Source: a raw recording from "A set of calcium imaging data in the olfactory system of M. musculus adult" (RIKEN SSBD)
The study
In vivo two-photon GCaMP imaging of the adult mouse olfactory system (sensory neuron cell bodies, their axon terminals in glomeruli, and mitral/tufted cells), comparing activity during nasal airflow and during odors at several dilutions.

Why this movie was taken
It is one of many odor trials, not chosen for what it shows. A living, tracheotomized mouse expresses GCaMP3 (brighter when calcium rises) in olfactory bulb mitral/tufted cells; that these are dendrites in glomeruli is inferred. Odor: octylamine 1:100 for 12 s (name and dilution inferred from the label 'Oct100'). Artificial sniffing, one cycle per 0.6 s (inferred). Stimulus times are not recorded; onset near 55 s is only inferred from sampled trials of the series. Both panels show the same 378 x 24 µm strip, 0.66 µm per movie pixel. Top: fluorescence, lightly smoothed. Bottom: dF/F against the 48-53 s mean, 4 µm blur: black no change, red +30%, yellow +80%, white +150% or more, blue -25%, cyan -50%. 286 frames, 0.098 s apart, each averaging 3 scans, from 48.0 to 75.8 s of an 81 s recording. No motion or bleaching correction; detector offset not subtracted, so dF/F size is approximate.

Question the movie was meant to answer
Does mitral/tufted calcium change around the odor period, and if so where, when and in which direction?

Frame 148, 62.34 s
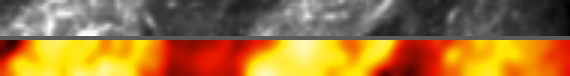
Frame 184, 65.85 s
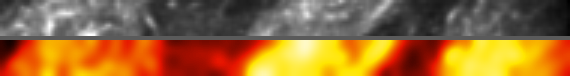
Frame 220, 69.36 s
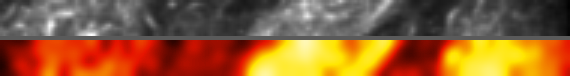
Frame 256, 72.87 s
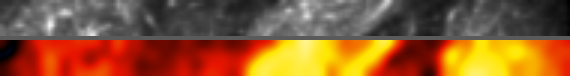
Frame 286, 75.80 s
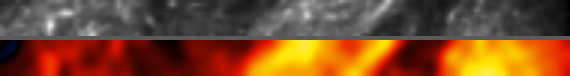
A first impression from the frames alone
Two strongly active glomeruli lose their sniff-locking at different rates after the inferred odor end. Seen: near 67 s the end patch swing falls from about 25% to 6-8% dF/F while its average stays near 87%. The middle glomerulus still swings by 30-35% around 85% at 69 s and loses this only by about 75 s. Both stay at 60-70% nearly 9 s after the inferred offset. Known: GCaMP3 decay is too fast to hold this plateau, and the middle tufts lose tens of percent within half a sniff. Inference: a steady source, such as octylamine retained in mucus, may drive the end patch, while residual odor is redelivered to the middle channel. Alternatively, persistent depolarization of the middle channel may amplify its weak airflow rhythm, since post-odor pulses are several times the pre-odor 5-8%. Average level and pulse depth therefore look like separately controlled outputs.

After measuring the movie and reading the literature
After odor, glomeruli lose sniff rhythm at different speeds
In four of four trials of one odor in apparently one field, two neighboring mouse olfactory-bulb glomeruli stayed active for about 9 seconds after the odor's inferred end, but one lost most of its sniff-by-sniff pulsing within about two seconds while the other kept pulsing for several seconds more; the cause is untested.

What is untested comes first. No valve record, odor detector, sensory-axon movie, dilution series or airflow stop was available, so the cause is inferred. All four trials share one odor, one dilution and apparently one field, so the claim covers two glomeruli.

Mitral/tufted dendrites carry two signals during odor: a raised average calcium level and a pulse with each sniff. The first reader said that after the inferred odor end near 67 s two neighbors keep the first and lose the second at different speeds. That is confirmed. In the main movie the end patch swing drops from 24% to 8% and then about 1% dF/F with its mean near 86-87%, while the middle glomerulus still swings 36% at 67.5-69.3 s and 10% after 73 s. It repeats in 4 of 4 trials: the middle swing halves at 70.3-71.4 s, the end swing at 67.4-68.6 s. Every tested part of each structure, a wider window and a measure without a sine fit agree.

Could processing produce it? Three-scan averaging and the spatial blur act alike before and after 67 s, the strip excerpt is fixed, and a synthetic rhythm shows the fit adds almost no phase error. Saturation fails, because the post-odor end level lies within its earlier pulsing range. Subpixel motion does not explain it; a 1.33 px jump in main at 72.6 s comes after both half-times. The single optical plane could mix pulsing and non-pulsing dendrites.

Some measurements cut against a simple story. The left patch also loses its rhythm early and the left gap is intermediate, so the middle glomerulus may be the exception, not the end patch.

Because the end patch fell by a quarter within each sniff during odor, slow indicator decay is a poor account of its plateau. Retained plus re-inhaled octylamine can hold means while swings fade in a toy model, better with a separate retained weight for the end patch, but imperfectly. Persistent bulbar activity is a serious rival. Simple amplification of the airflow rhythm is disfavored: middle pulses keep the odor phase until about 70 s, then move 88-116 degrees from the pre-odor phase in 4 of 4. A pump timing change could contribute to that shift. 'Separately controlled outputs' goes beyond the data.

The source paper could not be read. The nearest paper opened, PMC8059884, reports tonic and respiration-coupled glomeruli and slow offsets. What is left as new is different speeds of losing sniff-locking after offset under a held mean, and the search behind that was limited.

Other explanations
1. Persistent mitral/tufted or intraglomerular activity after odor (about 35%, may coexist). For: long plateaus; post-odor persistence appears in titles in the a check reference list (Matsumoto 2009, Patterson 2013). Against: alone it does not give slow fading of middle pulses. Axon imaging would separate it; not available.
2. Persistent depolarization amplifying the ordinary airflow rhythm (about 10% as main cause). For: at 67.5-71.1 s middle pulses are about 2-6 times the pre-odor swing. Against: early post-odor pulses stay within about 15 deg of the odor phase until 70.2 s in each trial, and later ones move away from the pre-odor phase in 4 of 4. Re-timing by the circuit is not excluded.
3. Indicator saturation: unlikely (<3%). The end patch's post-odor mean, 78-86%, lies within the range through which it pulsed during odor, 68-107%.
4. Motion, averaging or display: unlikely (<5%) for the fading rates. The 1.33 px jump in main at 72.6 s comes after both half-times; after 57 s the other three trials never exceed 0.45 px.
5. Changed pump timing after 67 s: cannot make two fading rates at one time, but could contribute to the late phase advance. The left patch moves the other way (58-94 deg later), but at 0.2-3.7% swing, so this is weak evidence against it.
6. Odor still delivered after 67 s: not excluded. Near-simultaneous changes in end and left patches near 67 s suggest a stimulus change then.
7. A general loss of rhythm that reaches all tissue, with the middle as the exception: partly open. The left patch and, less so, the left gap fade before the middle, and the left gap may be partly blur from its neighbors. Right gap is near noise and cannot decide it.

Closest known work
Nearest opened: PMC8059884 (passages). Glutamate input to mitral/tufted dendrites: the same odor can drive respiration-coupled signals in one glomerulus and tonic ones in another, and some signals return slowly to baseline after offset. Same: pulsed and tonic modes differ by glomerulus, slow offsets exist. Left as new: loss of sniff-locking after offset at glomerulus-specific speeds while the mean is held, plus the late phase advance; not seen in the passages read.
PMC7378796 (passages): sniff-locking of sensory, mitral and tufted activity, with odor-evoked phase advance in mitral cells. Same: odor advances phase. Differs: not about post-odor decay in the passages read.
PMC3610170 (passages): GCaMP2 mitral/tufted glomeruli with sniffing; offset responses can follow sniff bursts. Differs: sniffing here is imposed.
PMC6397952 (passages): mitral/tufted cells signalling concentration decrements; no post-odor rhythm result seen.
PMC6768483, PMC4585128, PMC5890244 (passages), PMC3027679 (opened, no match): nothing matching.
PMC6826284 (abstract only): tests with very soluble odors, relevant to retention.
Patterson 2013 (PMC3761593; not open) and Matsumoto 2009 (title only): leads, not tests.

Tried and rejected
Grey-panel dF/F was rejected for absolute size: display black level inflates it (end patch about twice), so colour-panel calibration was used.
Saturation, duplicate frames and clipping did not explain the result. My first motion check used epoch means and missed a brief 1.33 px jump in main at 72.6 s; the frame-by-frame check found it.
My first statement that the gap does not share the early loss was too strong: the left gap fades in between, and by first crossing fell below half as early as 67.2 s in main.
Amplification of the pre-odor airflow rhythm failed the simple phase test.
An antiphase late rhythm in the end patch, as expected if clean air strips retained odor, clears the worst off-frequency null only in main (3.1 vs 2.2) and 1_4 (5.0 vs 2.7), not in 1_1 or 1_5: not claimed.
Fitting itself: a synthetic decaying rhythm of fixed phase gave late phase errors of only -0.6 to -2.3 deg, and two decay constants stayed distinct (67.8 vs 69.6 s).

